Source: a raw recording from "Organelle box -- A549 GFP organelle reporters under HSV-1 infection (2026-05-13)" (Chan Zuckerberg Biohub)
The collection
Live A549 human lung adenocarcinoma cells, each well carrying one GFP-tagged organelle marker, are filmed uninfected or infected with mCherry-tagged herpes simplex virus 1 (HSV-1) at MOI 3. For this marker there are 9 uninfected fields (well D5) and 16 infected fields (well C5); fields of one well may overlap and are not independent replicates.

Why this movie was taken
It is one uninfected field for comparison with the infected well; nobody chose it for what it shows. Four panels show the same field. Top left: GFP-RAB11A, a recycling-endosome marker (maximum projection, perhaps not spanning the whole cell depth). Top right: label-free phase, one plane. Bottom left: viral mCherry channel, one plane; no virus was added to this well. Bottom right: Hoechst (DNA), one plane. Spinning-disk confocal, 0.352 µm per pixel. Only 8 frames, 3 h apart, at 0 to 21 h after virus was added to the infected wells; cells can move, divide or detach unseen between frames. Contrast is fixed, gamma 0.7, and the brightest parts can saturate; bleaching, drift and focus are uncorrected.

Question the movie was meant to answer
Without virus, do RAB11A distribution and brightness, cell shape, cell number and nuclei change over 21 h, and if so how?

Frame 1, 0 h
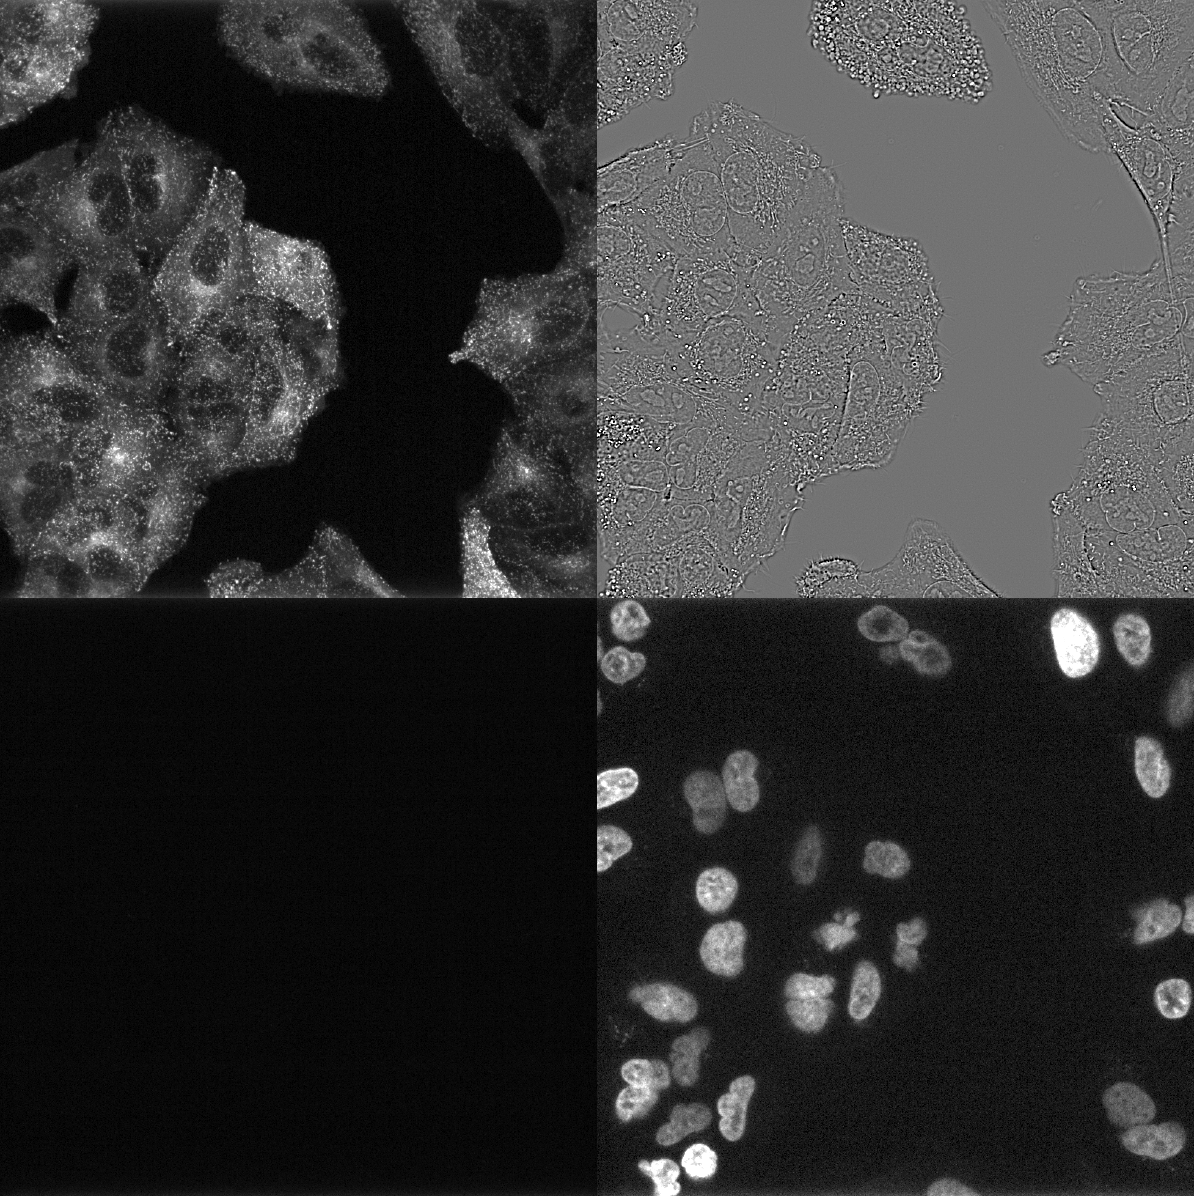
These A549 lung carcinoma cells sort and return internalised membrane through recycling endosomes, which GFP-RAB11A marks. From other work, active, GTP-bound RAB11A sits on these vesicles and recruits effectors and motors that carry receptors and adhesion proteins along microtubules and actin to the surface; inactive RAB11A is held soluble in the cytosol. HSV-1 uses recycling endocytic membranes for its envelope, and RAB11 is among the host factors this needs (PMC8262985), so this well asks how far the compartment, cells and nuclei drift over 21 h without virus.

At the start the cells are spread and joined in epithelial islands around open substrate. RAB11A marks many scattered puncta over a diffuse background, probably the soluble pool, which is weaker over nuclei. In several cells the puncta converge on a bright spot beside the nucleus, probably the recycling compartment near the centrosome; others carry RAB11A out to free edges. Brightness differs strongly between neighbours, probably through unequal expression.

Nuclei are mostly interphase, but many are lobed or cleft. The isolated upper cell holds two nuclei and at least two smaller rounded DNA bodies inside one outline, so it is probably binucleate with micronuclei or nuclear lobes: irregularity already present without virus. It is also packed with phase-contrasted granules, perhaps lipid droplets, lamellar bodies or stress vacuoles. The viral channel is empty, as expected.

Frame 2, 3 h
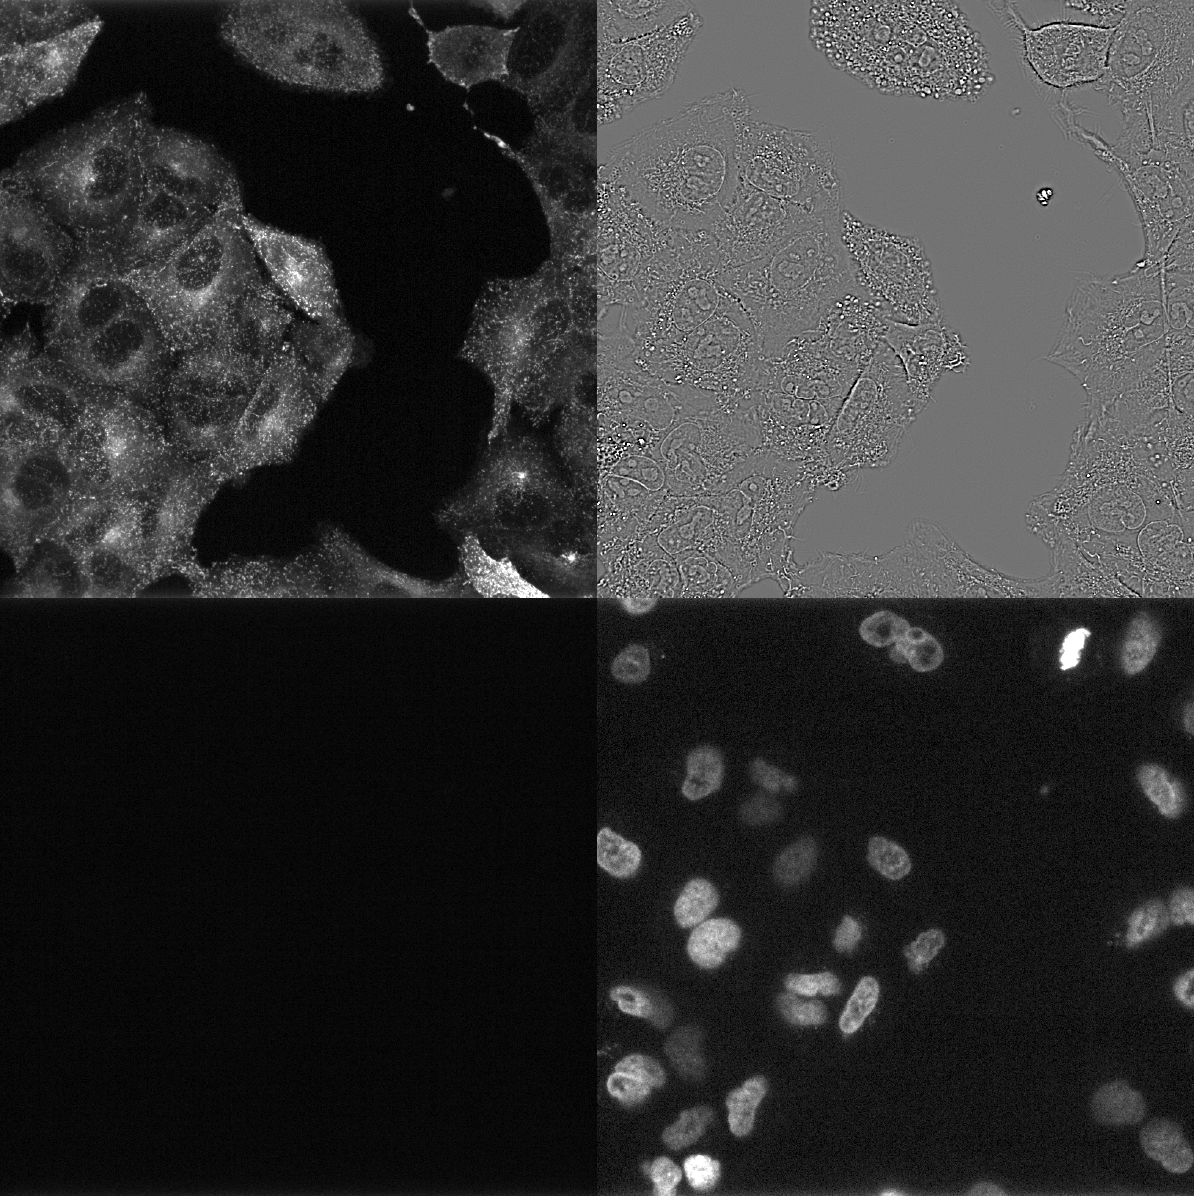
One cell in the upper right island has entered mitosis, so the uninfected population is cycling. Its nucleus, already large and the brightest for DNA at 0 h, probably replicated and in G2, has condensed into a dense bar, most likely a metaphase plate seen edge-on. The cell has drawn in from its former spread area, leaving thin strands that still hold the substrate. RAB11A is bright along its border and on beads on the strands, while its interior is more diffuse. That probably reflects membrane left on retraction fibres; in other mitotic cells, RAB11 endosomes gather near spindle poles, which is not resolved here.

In the upper left island, a second division has probably finished unseen: one lobed nucleus has been replaced by two smaller, dim ones with a cell border between them, each with its own RAB11A focus.

Elsewhere cells shift and reshape: one bright cell at the left island's free edge narrows, while cells along the lower gap spread outward. Recycling endosomes remain punctate with juxtanuclear foci. DNA signal is lower across nuclei in general, probably from focus or bleaching rather than a change in the cells. The viral channel stays empty.

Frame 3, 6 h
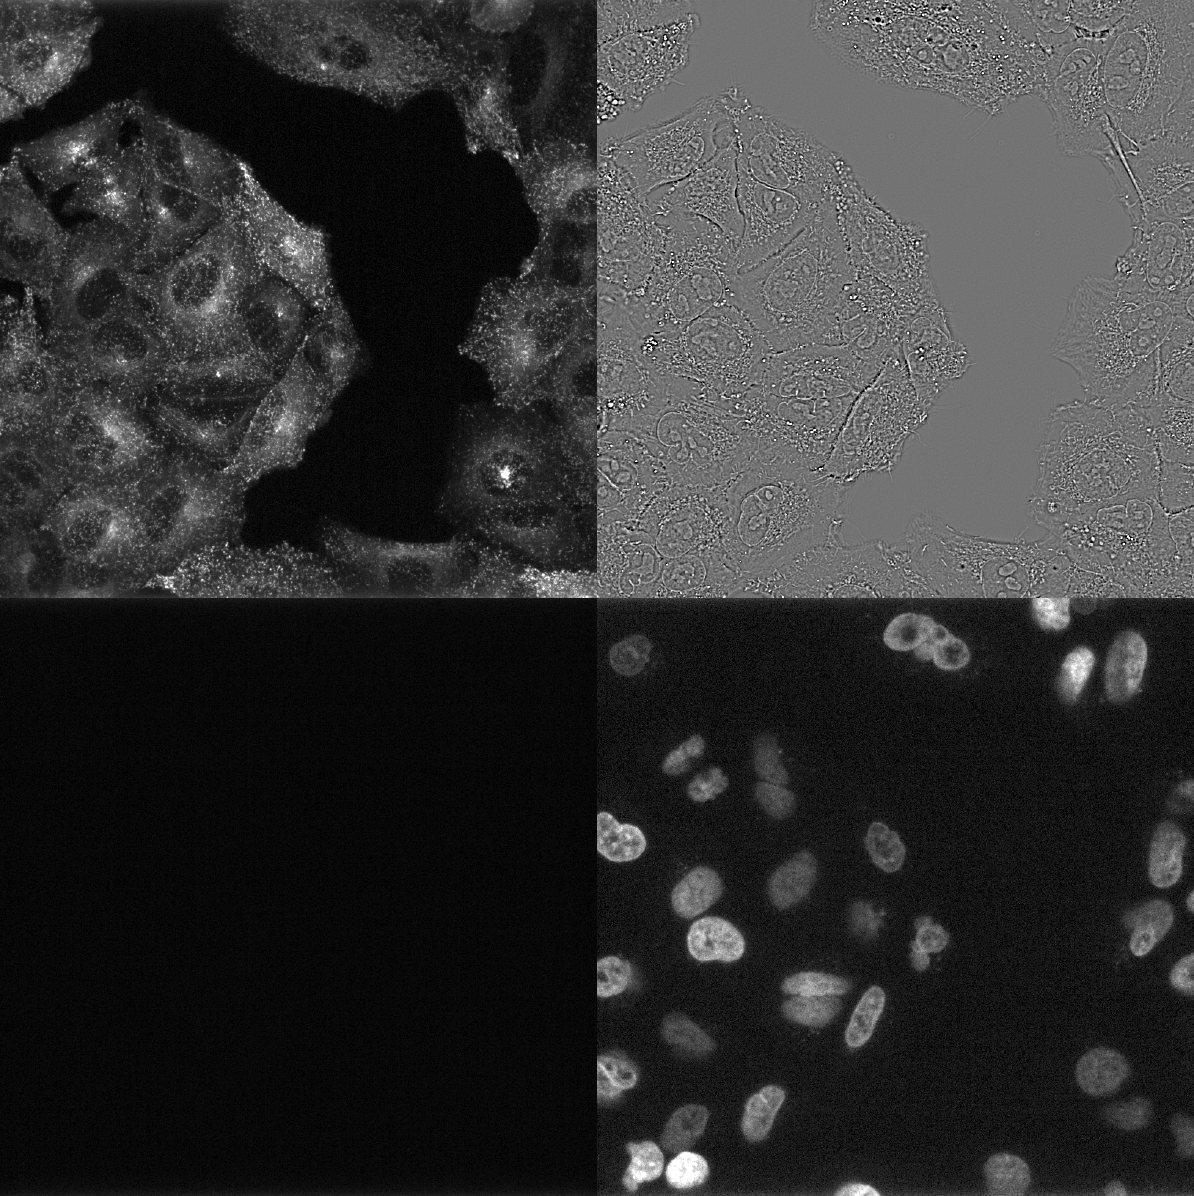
Division and spreading dominate this interval. The mitotic cell has probably finished dividing: its condensed plate is gone, and two bright interphase nuclei lie nearby, one near the frame edge, likely its daughters. In the upper left island, one large nucleus has been replaced by two small, irregular ones in separate cells, each with a RAB11A focus. That fits an unseen mitosis, with each daughter re-forming a pericentrosomal recycling compartment while small gaps between the cells remain.

The granular upper cell has flattened and now meets the right island; its nuclei moved together, supporting binucleation. At the left island's free edge, the bright cell that narrowed has spread again, so that narrowing was reversible shape change. Recycling may supply membrane and integrins for such spreading, though this is not shown.

In one lower right cell, RAB11A has gathered into a brighter cluster projected over the nucleus, perhaps by dynein-driven clustering. Elsewhere puncta persist, so uninfected cells can show strong focal RAB11A. The viral channel remains empty.

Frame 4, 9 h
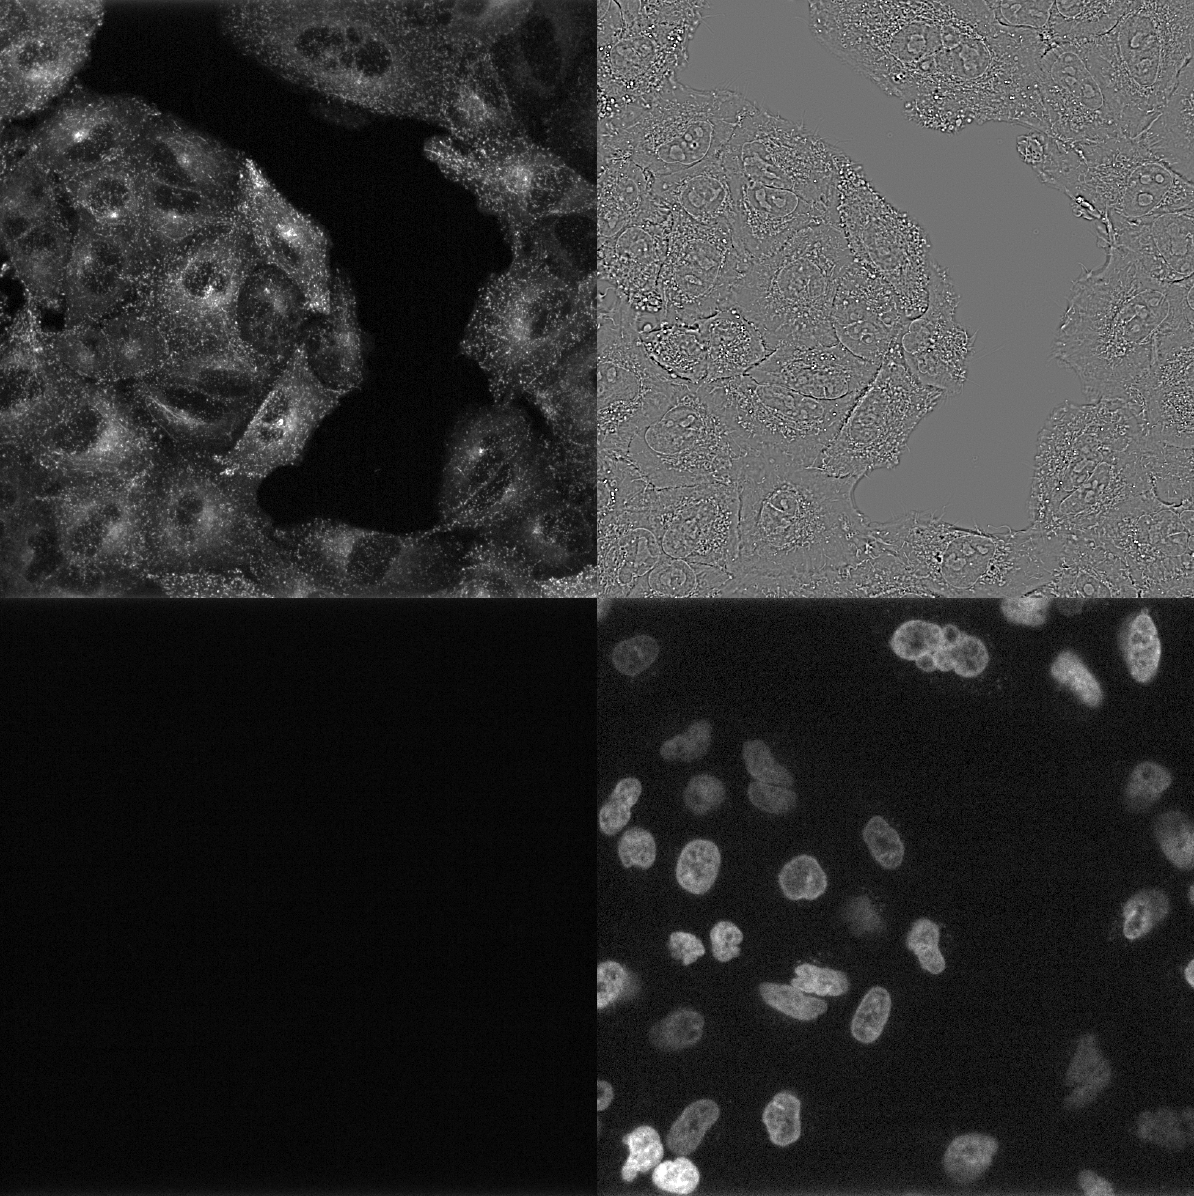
Further divisions and closure of the open substrate mark this interval. Mid-left in the left island, one large, DNA-bright nucleus has been replaced by two small, irregular ones in a granular pair with sharp phase borders, most likely daughters of an unseen mitosis. RAB11A forms only weak foci in them, perhaps because the recycling compartment is still reassembling. The earlier upper-left daughters now have smoother, dimmer nuclei, and the gaps around them have closed, consistent with respreading and decondensation.

The lower right cell whose RAB11A had clustered over a single round nucleus has probably divided too. Two abutting nuclei lie in its place, a line of RAB11A puncta runs between them like a new cell border, and a smaller focus sits on the outer side of each. Its strong cluster may therefore have been split between daughters rather than simply dispersed, though a neighbour's nucleus moving up against it cannot be excluded.

The upper-left cells now meet the island, and cells along the lower gap have joined the lower right cell. On the right island, a cell extends a blunt, RAB11A-rich protrusion into the gap, perhaps through polarised recycling. The binucleate cell's small DNA bodies are clearer, at least three lying beside its two nuclei, probably micronuclei or nuclear lobes. The viral channel stays empty.

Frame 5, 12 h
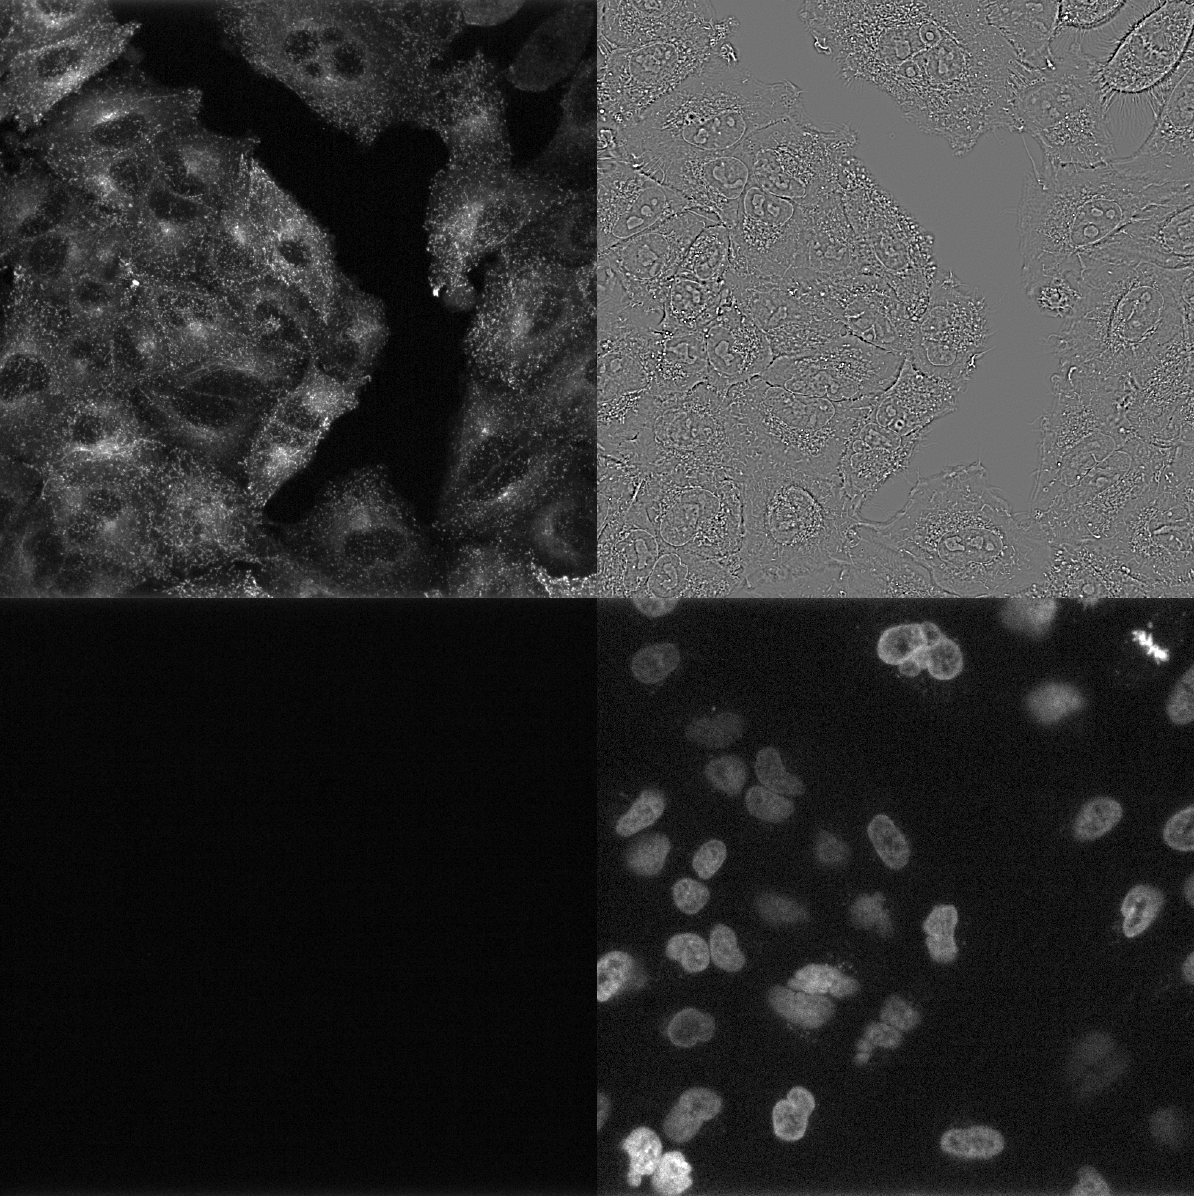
The population is still cycling: an upper right island cell is now in mitosis, and two left island cells have probably divided unseen. The mitotic cell's DNA forms a dense, ragged bar, probably a metaphase plate, and retraction fibres fan out from its narrowed body. Its RAB11A is dim and diffuse with no resolvable puncta, but it was already dim at 9 h, so the dimness need not come from mitosis. Beside it, a second cell, mostly cut off by the frame edge, has also rounded up on retraction fibres with smooth RAB11A, and is probably mitotic too.

In the mid-left, two small nuclei replace one large one. The bright cell low on the free edge now has two nuclei with small DNA bodies, suggesting a missegregating division. Its RAB11A gathers at opposite ends, as if each daughter were rebuilding its own recycling compartment. The earlier mid-left daughters' nuclei have become smoother and rounder.

A cell below the gap has spread into it, and the right island's blunt protrusion has given way to a broader edge. Several juxtanuclear foci have weakened into scattered puncta, through redistribution or focus. The binucleate cell's DNA bodies exclude RAB11A, as nuclei do. The viral channel stays empty.

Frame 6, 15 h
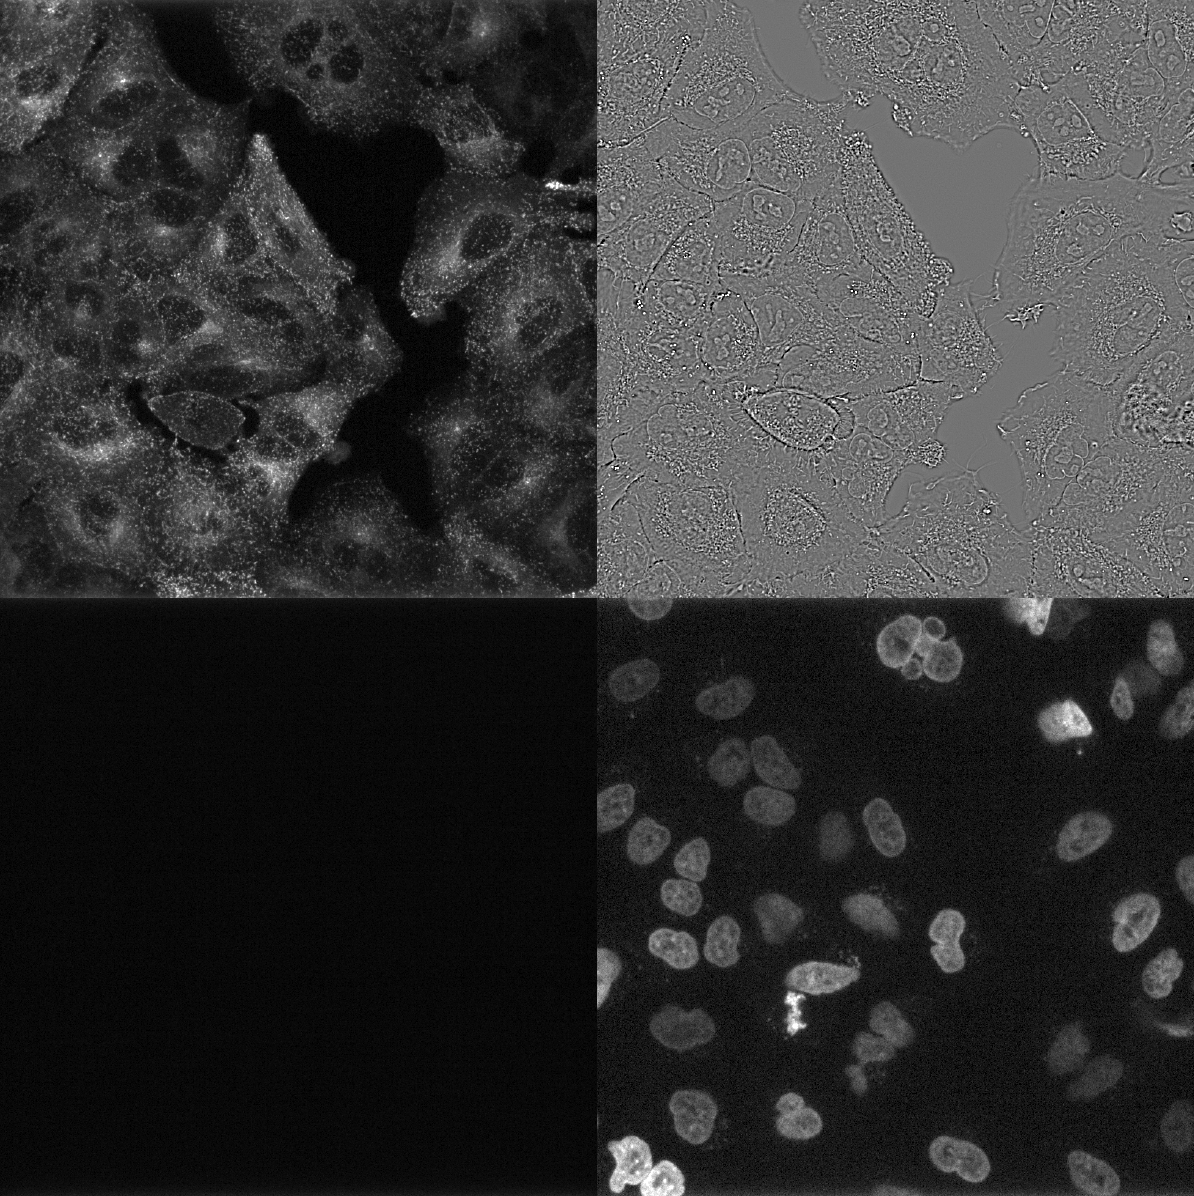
Proliferation continues: a left island cell is now in mitosis, while the upper right mitosis from 12 h has ended. Of two abutting nuclei at 12 h, the lower has condensed into a ragged bar, probably a metaphase plate seen edge-on. Its cell has drawn in to a spindle shape, opening gaps crossed by RAB11A-positive threads, probably retraction fibres. RAB11A outlines the border as in the 3 h mitosis, but the interior here still carries many small puncta over its diffuse signal, so endosomes need not disappear at metaphase. In the upper right, interphase nuclei, probably including the daughters, now lie among respread cells.

The left island now meets the binucleate cell, splitting the open substrate, and the right island's edge cell has advanced with a broad lamella. Elsewhere RAB11A stays punctate with juxtanuclear foci. The binucleate cell's DNA bodies are now sharply rounded and distinct, favouring micronuclei over lobes.

One right island cell has narrowed and its nucleus become bright and angular, through compaction or focus. At the right margin, a granular rounded body with a DNA crescent may be a dying cell or debris atop the monolayer. The viral channel stays empty, so neither needs virus.

